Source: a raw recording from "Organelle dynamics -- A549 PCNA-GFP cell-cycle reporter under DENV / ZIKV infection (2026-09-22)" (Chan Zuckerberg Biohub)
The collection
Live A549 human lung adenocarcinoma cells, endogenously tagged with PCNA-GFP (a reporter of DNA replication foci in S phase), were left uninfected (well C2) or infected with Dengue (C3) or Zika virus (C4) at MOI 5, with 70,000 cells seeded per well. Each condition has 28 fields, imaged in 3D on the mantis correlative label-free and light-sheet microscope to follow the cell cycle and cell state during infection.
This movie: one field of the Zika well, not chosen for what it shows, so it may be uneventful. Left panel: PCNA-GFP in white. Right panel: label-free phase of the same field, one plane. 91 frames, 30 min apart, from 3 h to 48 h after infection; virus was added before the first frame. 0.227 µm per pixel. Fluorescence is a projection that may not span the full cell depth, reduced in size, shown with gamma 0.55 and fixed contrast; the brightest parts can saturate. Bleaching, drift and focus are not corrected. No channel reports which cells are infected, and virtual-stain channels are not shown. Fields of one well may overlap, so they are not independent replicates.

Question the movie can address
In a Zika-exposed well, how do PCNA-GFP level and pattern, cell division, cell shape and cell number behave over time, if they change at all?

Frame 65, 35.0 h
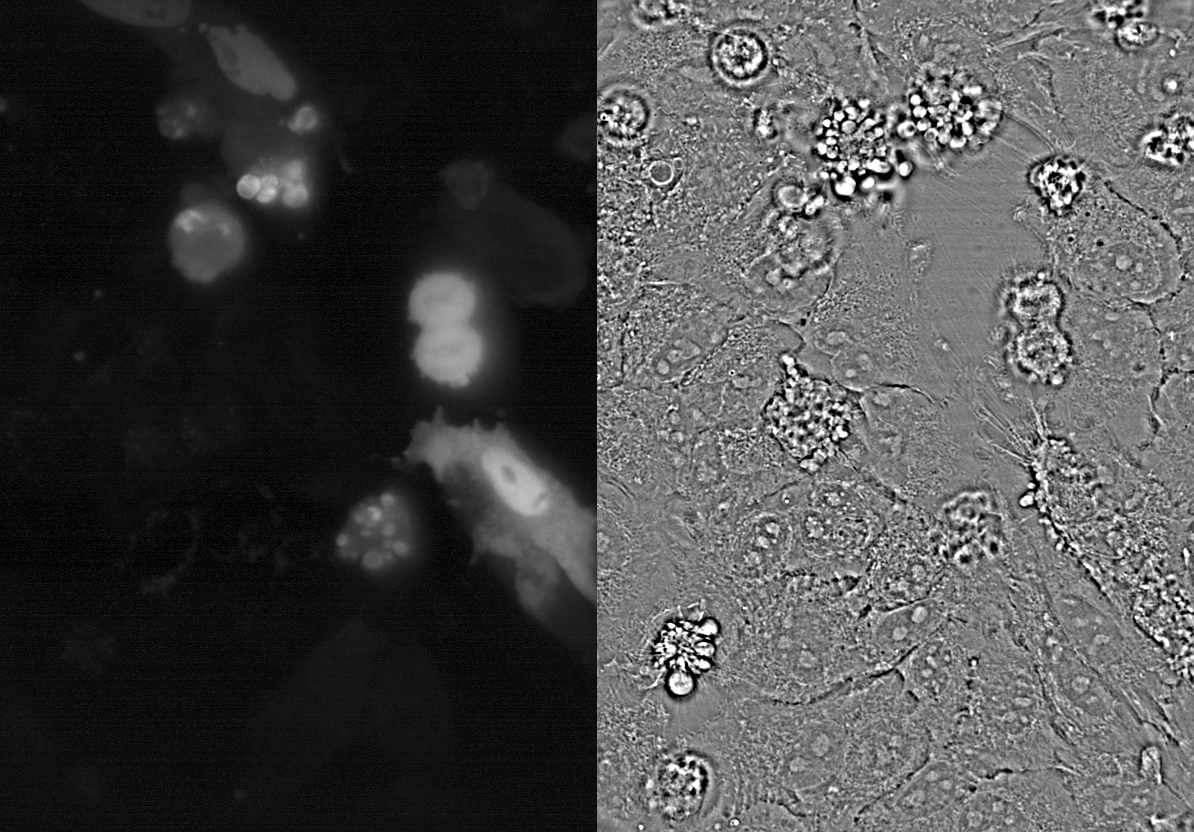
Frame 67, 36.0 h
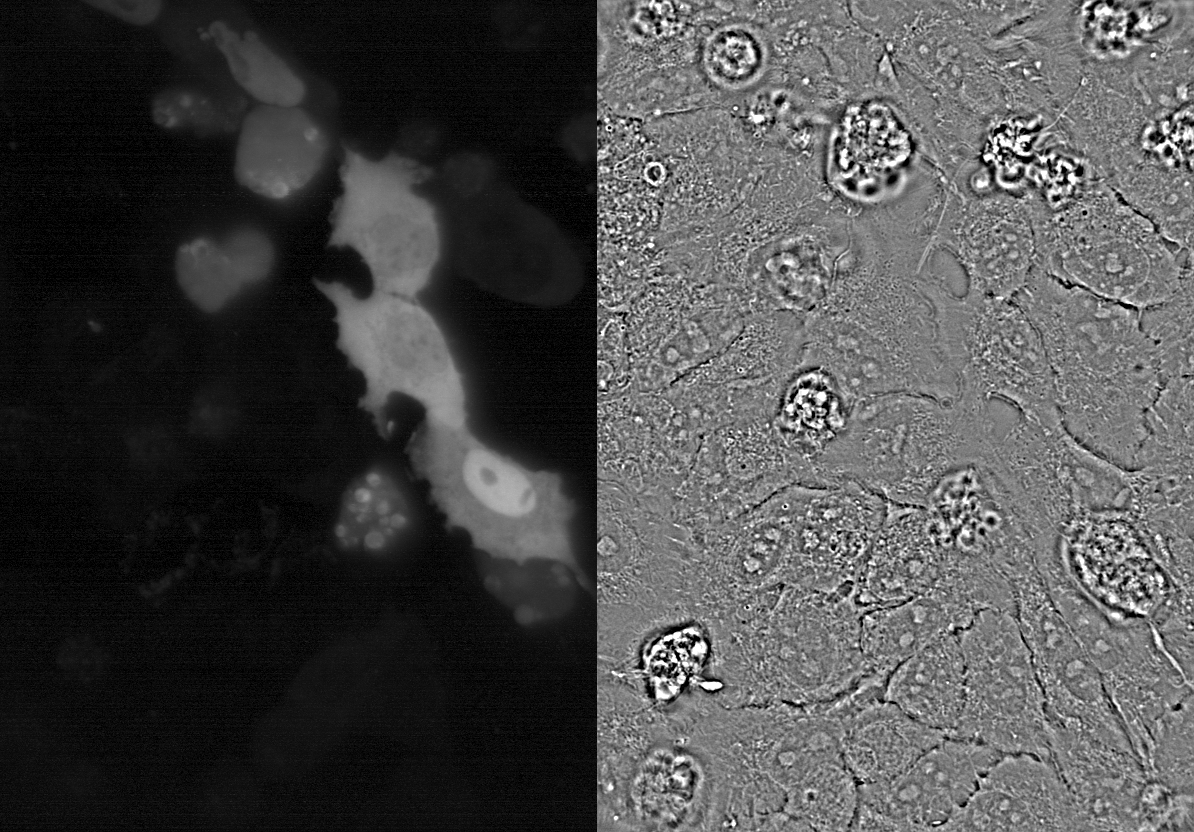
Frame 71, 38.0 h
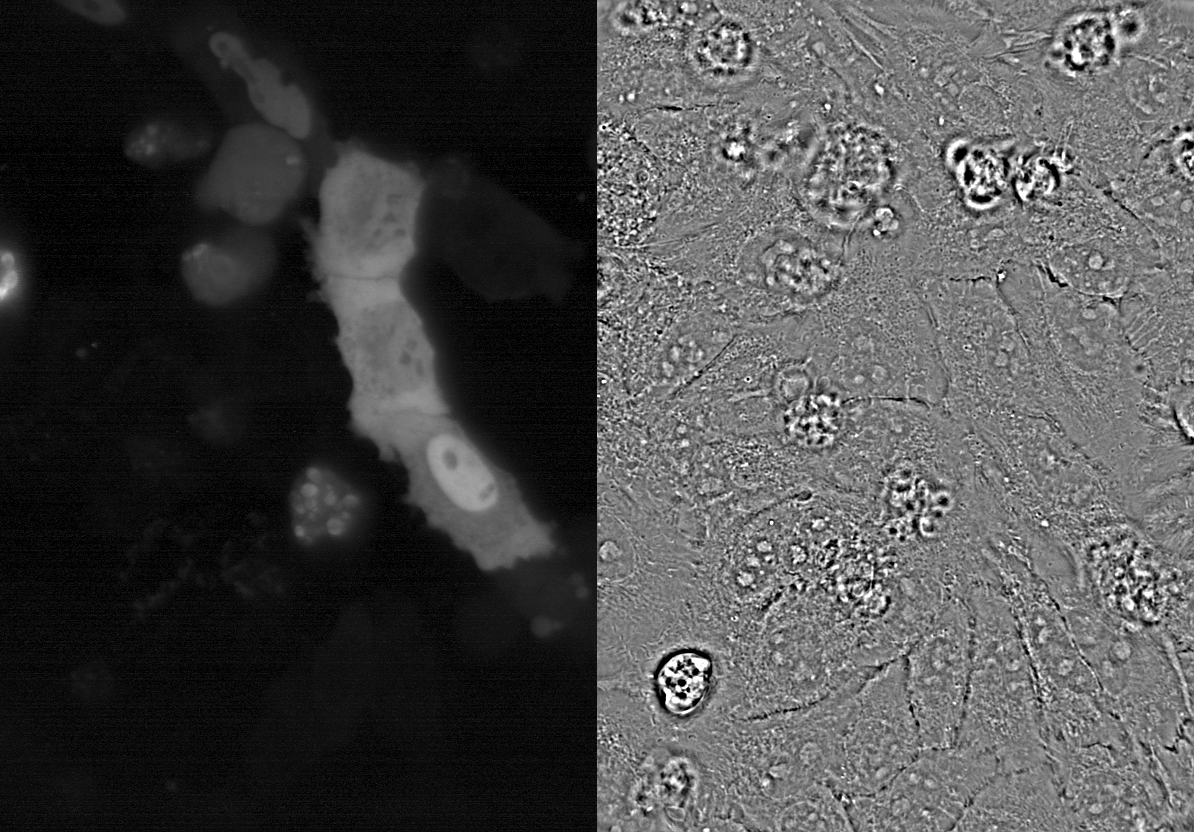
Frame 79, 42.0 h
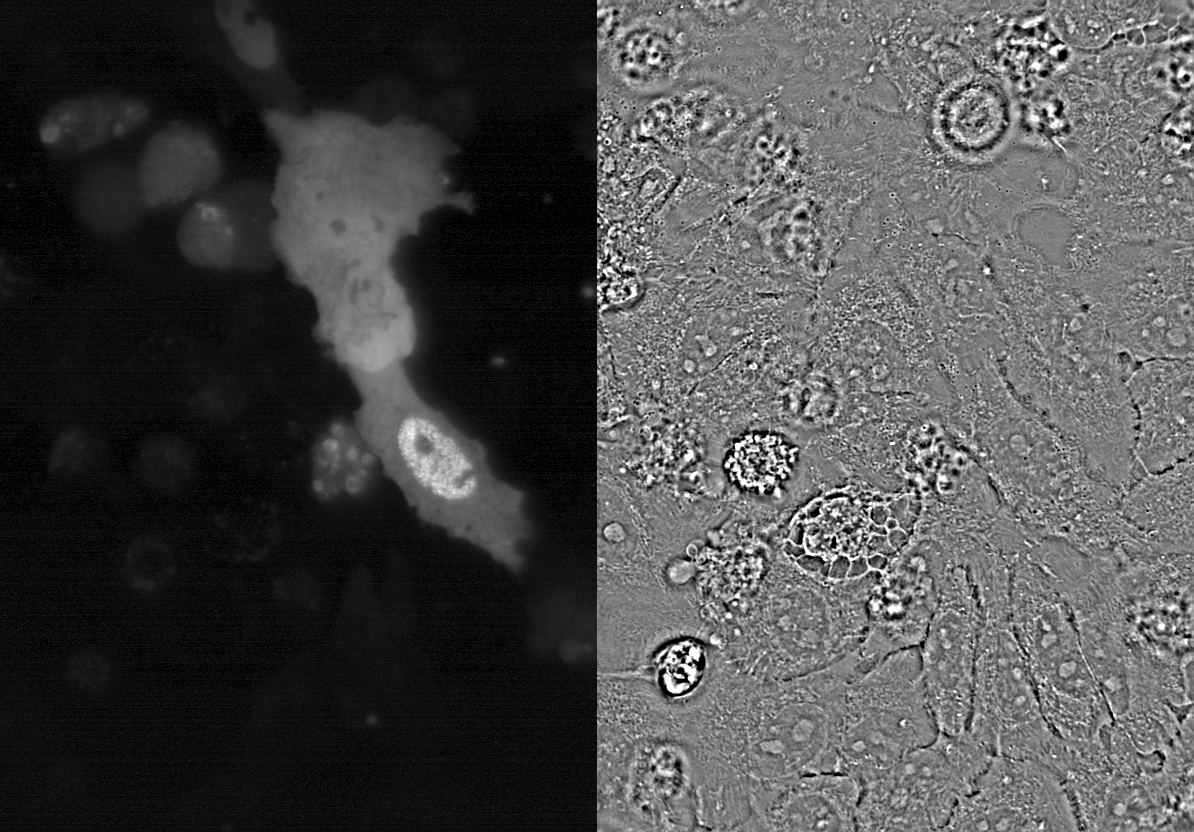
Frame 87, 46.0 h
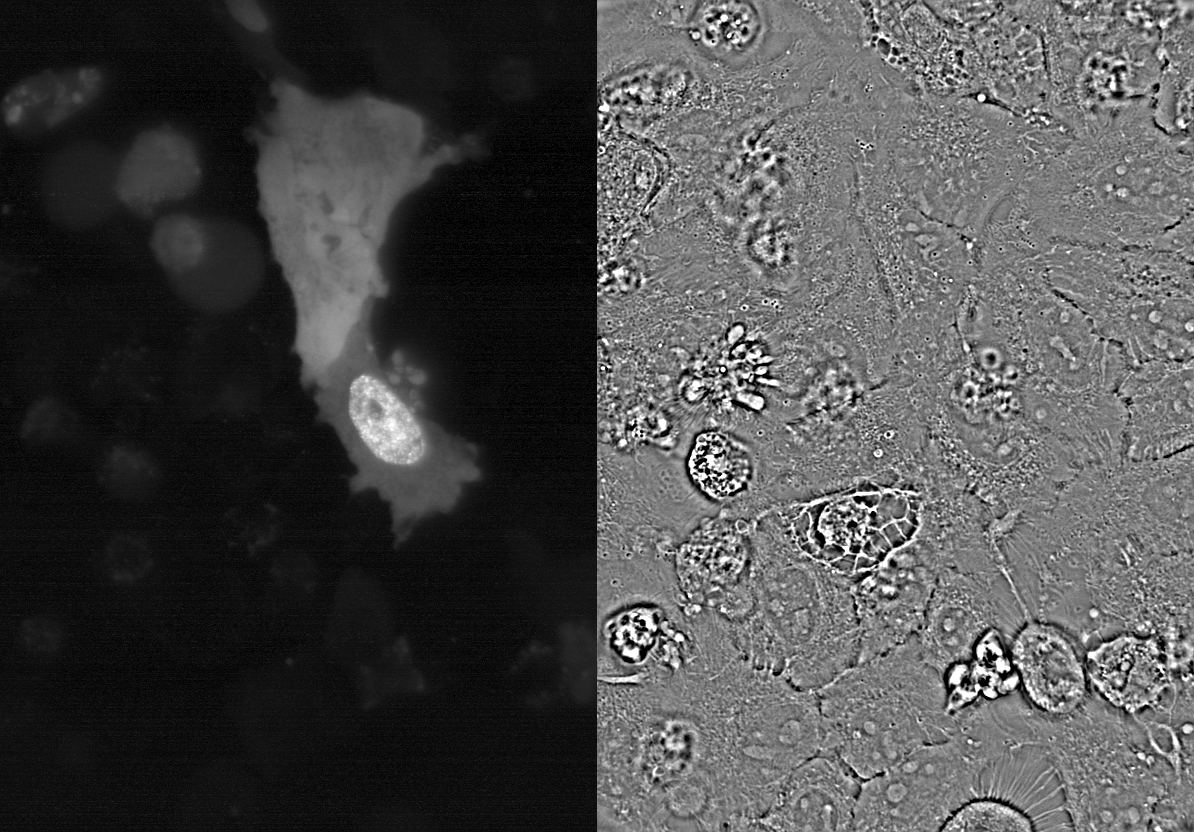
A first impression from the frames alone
Both daughters re-form nuclei and spread but do not re-concentrate PCNA there for up to 13 h. The frames show both daughters respread by 36 h. Their nuclei first look darker than the cytoplasm, and nucleoli are visible by 37-39 h, but nuclear PCNA stays close to cytoplasmic level to 48 h. The notes report about 0.7-1.3 times cytoplasm, against roughly twofold within about an hour in the 8 h, 22 h and uninfected daughters. Both sisters share the defect, while the touching tagged cell keeps a PCNA-rich nucleus and starts S. Inference: the fault is inherited from the mother or arose at this mitosis, and concerns import, retention or envelope sealing. Proteolysis of nucleoporins by Zika protease in other cells is one candidate, but no channel shows that these cells are infected. Thick cytoplasm above and below the nucleus in the projection could also hide moderate enrichment.

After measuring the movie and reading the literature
Nuclear protein leaks before division, stays spread after
In one field of a Zika-exposed well, one dividing cell out of nine examined lost its nuclear replication protein PCNA to the cytoplasm over at least 1.5 hours before rounding up, and both of its daughters then kept PCNA almost evenly spread between nucleus and cytoplasm for 13 hours, though whether the virus caused this is untested.

What cannot be tested here comes first: no channel shows infection, there is only one nuclear reporter, and only a projection is available. Cause and mechanism are therefore inference. The finding is one lineage in one field.

PCNA is nuclear in interphase and floods the cell when the nuclear envelope breaks down (PMC5464964). The first reader said both daughters of the 35 h division fail to regain it. They do fail, 2 of 2. Ellipse-and-ring ratios rise from 0.84-0.95 to only 1.0-1.2 by 13 h, and moving the outlines 8 px gives 0.88-1.25. Hand discs are less extreme, up to about 1.5, so slight enrichment is possible. The reader's "darker nucleus" holds only for about 2 h; later the dark patch lies beside the nucleus.

Comparison used 19 daughter nuclei from about 11 divisions in six movies. Sixteen showed clear nuclear enrichment, usually rising well above twofold. Three did not fit neatly: a Zika pair at 1.3-2.1 and a mock nucleus at 1.7-2.3. Weak enrichment alone is thus neither unique to this division nor specific to Zika. Fixed, badly fitted outlines also pulled some controls down to 1.17-1.5.

The stronger result lies before division. The mother's ratio was about 5.6 to 32.0 h, then 2.5 at 32.5 h, 2.15, 1.8 and 1.7 at 34.0 h. Nucleoli and nuclear outline remained visible to 33 h, and rounding came at 34.5 h. Nuclear PCNA fell as cytoplasmic PCNA doubled, so this is not cytoplasm brightening alone, although retraction contributes after 33 h. In 8 of 8 other mothers (4 Zika, 3 mock, 1 dengue) the ratio stayed at about 5-15 until the frame before rounding. Different methods place the onset at 31.5-32.5 h.

The fault therefore most likely began before mitosis, not at envelope re-formation. Linking mother and daughters by one defect is the simplest reading, about 50%. Against it, the weakly enriched Zika pair came from a mother with no early leak. Slow prophase, cell sickness or a PCNA-specific fault remain. The projection could compress ratios toward 1, but not readily produce the mother's drop within one frame interval beside a normal touching cell.

The nearest opened paper, PMC7354628, reports nucleoporin loss in Zika-infected Huh-7 cells, fixed and without mitosis. The live sequence was not found in the searches made, and the record has no paper. Next: archive z-planes, an NLS reporter, nucleoporin, lamin and viral-antigen staining, and a count over all fields.

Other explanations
1. Abnormally slow prophase or partial envelope breakdown in the mother, plus a separate or consequent daughter fault: about 20%. For: the cell retracts at 33.5-34 h, and cell thickening there raises apparent cytoplasm. Against: the fall began by 32.5 h while spread, with nucleoli to 33 h, and nuclear level itself fell.

2. Sickness or sublethal caspase activity altering permeability: about 12%. For: many apoptotic neighbours. Against: both daughters are flat and alive at 13 h.

3. PCNA-specific loss of retention, altered tag, or export: about 10%. One reporter cannot exclude it. The mother's cytoplasmic PCNA was already higher (0.085) than in the eight comparison mothers (0.02-0.055).

4. Projection or outline error: about 6% for the whole effect. Out-of-focus cytoplasm over the nucleus pulls ratios toward 1 and may hide modest enrichment. Against: other daughters in the same projection exceed 2, target shifts give only 0.88-1.25, and the mother changed from about 5.6 to 2.5 in one frame interval.

5. Bleaching, drift, saturation, repeated frames: about 2%. No repeated frames, and the touching cell is normal.

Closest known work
Nearest opened: PMC7354628. Zika infection of Huh-7 cells reduces TPR, Nup153 and Nup98 at 24 h and disrupts nuclear-pore ring staining, with NS2B3 implicated. Same: a plausible pore fault at this time. Differs: fixed cells, no mitosis, no PCNA, no lineage. Left as new: the live order of events, namely a leak before rounding, division, then two surviving daughters that do not re-concentrate PCNA.

PMC13561880 (opened): losing Nup62 in mitosis gives poor import in daughters. Differs: engineered, no virus.

PMC5464964 (opened): endogenous PCNA is nuclear in interphase and drops at envelope breakdown. The normal pattern.

PMC11379398 and PMC11835388 (opened): Ankle2, a Zika target, is needed for nuclear reassembly in Drosophila. Acts at mitotic exit; no PCNA in the passages read.

PMC5180086 (opened): Zika raises abnormal mitoses and progeny death in neural progenitors. Differs: chromosome errors rather than loss of nuclear protein.

PMC11796389 (abstract only): NS4A-ANKLE2.

PMC13288479 (abstract only): Zika vesicles cluster at one side of the nucleus, including in A549. May explain the dark patch; untested.

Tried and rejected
Automatic segmentation of the target daughters was not used, because their nuclei lack contrast. Mother auto-tracking failed after frame 50, and several half-maximum masks merged or failed (mother f52, f54, f62 and mock C_2_0140). Total-PCNA conservation in the mother was tried and is unusable because regions merge with neighbours. Rejected: the dark patch after 37 h as the nucleus; origin only at mitotic exit. Not rejected: modest late enrichment up to 1.5. Placement was not blind.

